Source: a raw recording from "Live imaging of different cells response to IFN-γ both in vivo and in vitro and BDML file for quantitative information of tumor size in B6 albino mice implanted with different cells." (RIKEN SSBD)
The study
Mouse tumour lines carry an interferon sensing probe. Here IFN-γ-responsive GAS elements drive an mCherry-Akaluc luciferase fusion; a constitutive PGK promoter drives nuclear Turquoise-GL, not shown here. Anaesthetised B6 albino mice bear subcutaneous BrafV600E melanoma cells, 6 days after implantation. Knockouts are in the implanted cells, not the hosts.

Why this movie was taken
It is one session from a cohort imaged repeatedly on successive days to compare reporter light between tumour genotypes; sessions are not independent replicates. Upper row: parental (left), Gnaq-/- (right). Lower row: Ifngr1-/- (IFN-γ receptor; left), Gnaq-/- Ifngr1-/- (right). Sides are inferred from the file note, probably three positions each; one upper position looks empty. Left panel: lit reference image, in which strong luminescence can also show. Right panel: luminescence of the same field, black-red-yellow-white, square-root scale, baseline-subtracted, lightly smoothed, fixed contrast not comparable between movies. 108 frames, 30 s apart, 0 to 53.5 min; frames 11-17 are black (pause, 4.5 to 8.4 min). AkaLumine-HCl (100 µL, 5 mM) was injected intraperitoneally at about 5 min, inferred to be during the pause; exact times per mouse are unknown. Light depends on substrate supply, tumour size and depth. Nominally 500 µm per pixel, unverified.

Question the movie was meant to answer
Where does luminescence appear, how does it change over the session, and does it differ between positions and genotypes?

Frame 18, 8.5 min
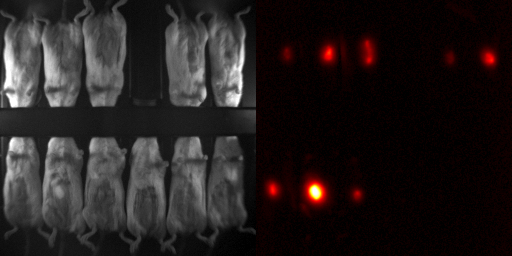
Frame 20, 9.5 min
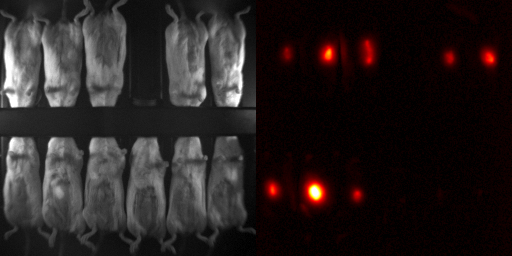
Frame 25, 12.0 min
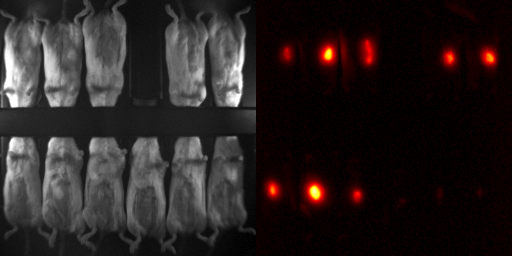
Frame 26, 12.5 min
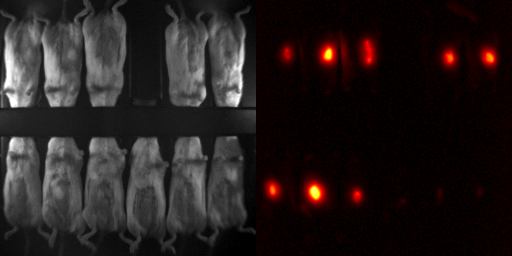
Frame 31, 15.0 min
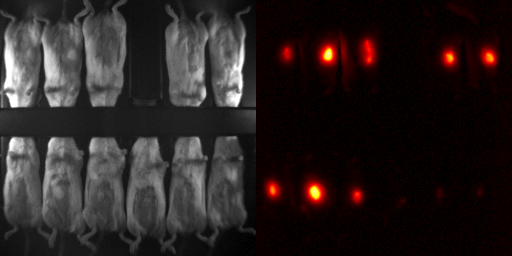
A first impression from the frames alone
Reporter light nearly vanishes only at the double-knockout positions, though neither single knockout is dim. Frames: all three double-knockout foci load and then clear substrate, yet their cores peak roughly fiftyfold below the faintest Ifngr1-/- core, while Ifngr1-/- and Gnaq-/- tumours overlap with parental. This is not additive: removing either gene leaves strong light and removing both leaves almost none. Knowledge: GAS elements respond to STAT1 dimers, which cytokines other than IFN-γ can also produce, and Gαq drives phospholipase C signalling. Inference: Gαq may support a receptor-independent input to the reporter or survival of receptor-null cells. Alternatives are poor engraftment, immune rejection, a low-reporter clone or a side-assignment error. The same positions are also dimmest on other days, but by smaller margins, and those sessions are not independent.

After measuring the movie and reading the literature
Double-knockout melanomas barely glow; paper already reports it
In one cohort, three of three melanomas lacking both the interferon-gamma receptor and the Gq protein gave tens of times less reporter light than tumours lacking either one, but a second cohort shows a much smaller gap and the authors' paper already covers the comparison.

No test that would identify the cause can be run on these movies: there is no Turquoise-GL channel, tumour mass, second clone, Gnaq rescue or JAK inhibition. What follows separates the light that is seen from the biology that is not.

On July day 6, three of three melanomas lacking both Ifngr1 and Gnaq are dimmer than all eight other tumours, the nearest by 33-fold. Against Ifngr1-/- tumours the gap is 69-fold on average and 36-fold between nearest animals. Neither single knockout is dim in that session. The faint foci are real: they exceed the empty slot 17- to 20-fold and load and clear substrate. Smoothing and baseline subtraction treat all foci in a frame alike, and display clipping of the brightest Ifngr1-/- tumour can only understate the gap.

Double knockouts fall below every single-knockout tumour in four of four other testable sessions, from two cohorts, but the size does not carry over. July gaps against Ifngr1-/- are 15-, 36- and 69-fold on days 3, 4 and 6; May gaps are 3- and 5-fold on days 3 and 6. On May day 3 a parental mouse is as faint. On May day 6 both single knockouts are about threefold below parental, and the combined effect is nearly multiplicative: interaction index 1.6, against 103 on July day 6. Strong non-additivity is thus seen in one cohort only.

Scaled to pre-injection camera noise, which assumes equal settings, double-knockout light is flat from day 3 to day 6 in both cohorts while other genotypes brighten. Fewer or silenced cells would do this, as would absent induction. Focus size does not decide it, because sizes overlap on July days 3 and 4.

The experiment is almost certainly Tanaka et al. 2021, PMC10511040, which I opened. Its text says Gnaq-/- tumours are markedly brighter than double knockouts, neither single knockout differs significantly from parental, tumour volume confounds light, and Turquoise-GL was reduced in double-knockout cells although the normalised ratio remained low. It asks why Ifngr1-/- cells exceed double knockouts by flow cytometry and suggests cytokines other than IFN-γ. By caption, Fig. 4A and 4B plot light and volume for all four genotypes on days 3-7; I could not view them.

The observation is confirmed and already covered. The interpretation is partly supported: a receptor-independent per-cell difference is published, while a cell-intrinsic Gαq role is untested. The reader's own refuting condition, low Turquoise-GL, is partly met. A clone effect remains a serious rival because the receptor knockouts were single-cell cloned. What is left is the size of the gap and its disagreement between cohorts.

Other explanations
Main-cause probabilities; the remainder lies with the mixture.
1. Clone effect (about 20%): Ifngr1 knockouts passed through single-cell dilution cloning. For: all animals in a cohort look alike, and noise-scaled double-KO light is already low on day 3. Against: cells for injection were sorted to equal Turquoise-GL. Number of clones not found; needs a second clone, untested.
2. Immune killing or reporter loss after Gq removal (about 10%). For: authors describe a tumour-killing microenvironment without Gq; light flat over days. Against: Gnaq-/- alone brightens.
3. Cell-intrinsic Gαq input to GAS independent of IFNGR1 (about 5%). For: lower per-cell activity in double KO than Ifngr1-/-. Against: Gnaq-/- alone has a higher ratio than parental; May day 6 is near multiplicative. Needs rescue and JAK inhibition, untested.
4. Wrong side assignment (about 3%). Against: paper says Gnaq-/- is markedly brighter than double KO, as inferred here.
5. Substrate or processing artefact (under 2%). Against: loading and clearance seen; ordering against both single knockouts in 5 of 5 movies. Baseline subtraction and smoothing act alike on all foci of one frame; square-root display was inverted. Clipping of Ifngr1-/- mouse 2 could only understate the gap. Map choice shifts the fold (69 or 97), not the ordering.

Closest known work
PMC10511040 (opened; almost surely the source): same four lines, assay and ordering, with per-cell normalised data and an authors' explanation. Left over: only the size of the Ifngr1-/- to double-KO light gap, its widening by day, and its mismatch between cohorts, all of which its Fig. 4A may show.
Konishi et al. 2021, Cancer Research: not found in the archive, not opened; described by the source paper as showing Gq-driven PGE2 secretion and immune evasion in these cells.
PMC11003454 and PMC13574563 (abstracts only, not opened): foreign reporters can provoke suppression of expression or rejection; no Gnaq or Ifngr1 knockout mentioned.
Checks gave nothing closer.

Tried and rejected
Substrate or display artefact: rejected. First colour-map inversion: overstated the fold and made double-KO foci look smaller; replaced. Smaller foci as a sign of smaller tumours: withdrawn after a check. Display values compared across days: invalid; replaced by a noise-scaled estimate, inferred. July day 9: no double KO; only shows Ifngr1-/- is not dim. Tumour size in the lit panel: not measured, tumours are not delineated.

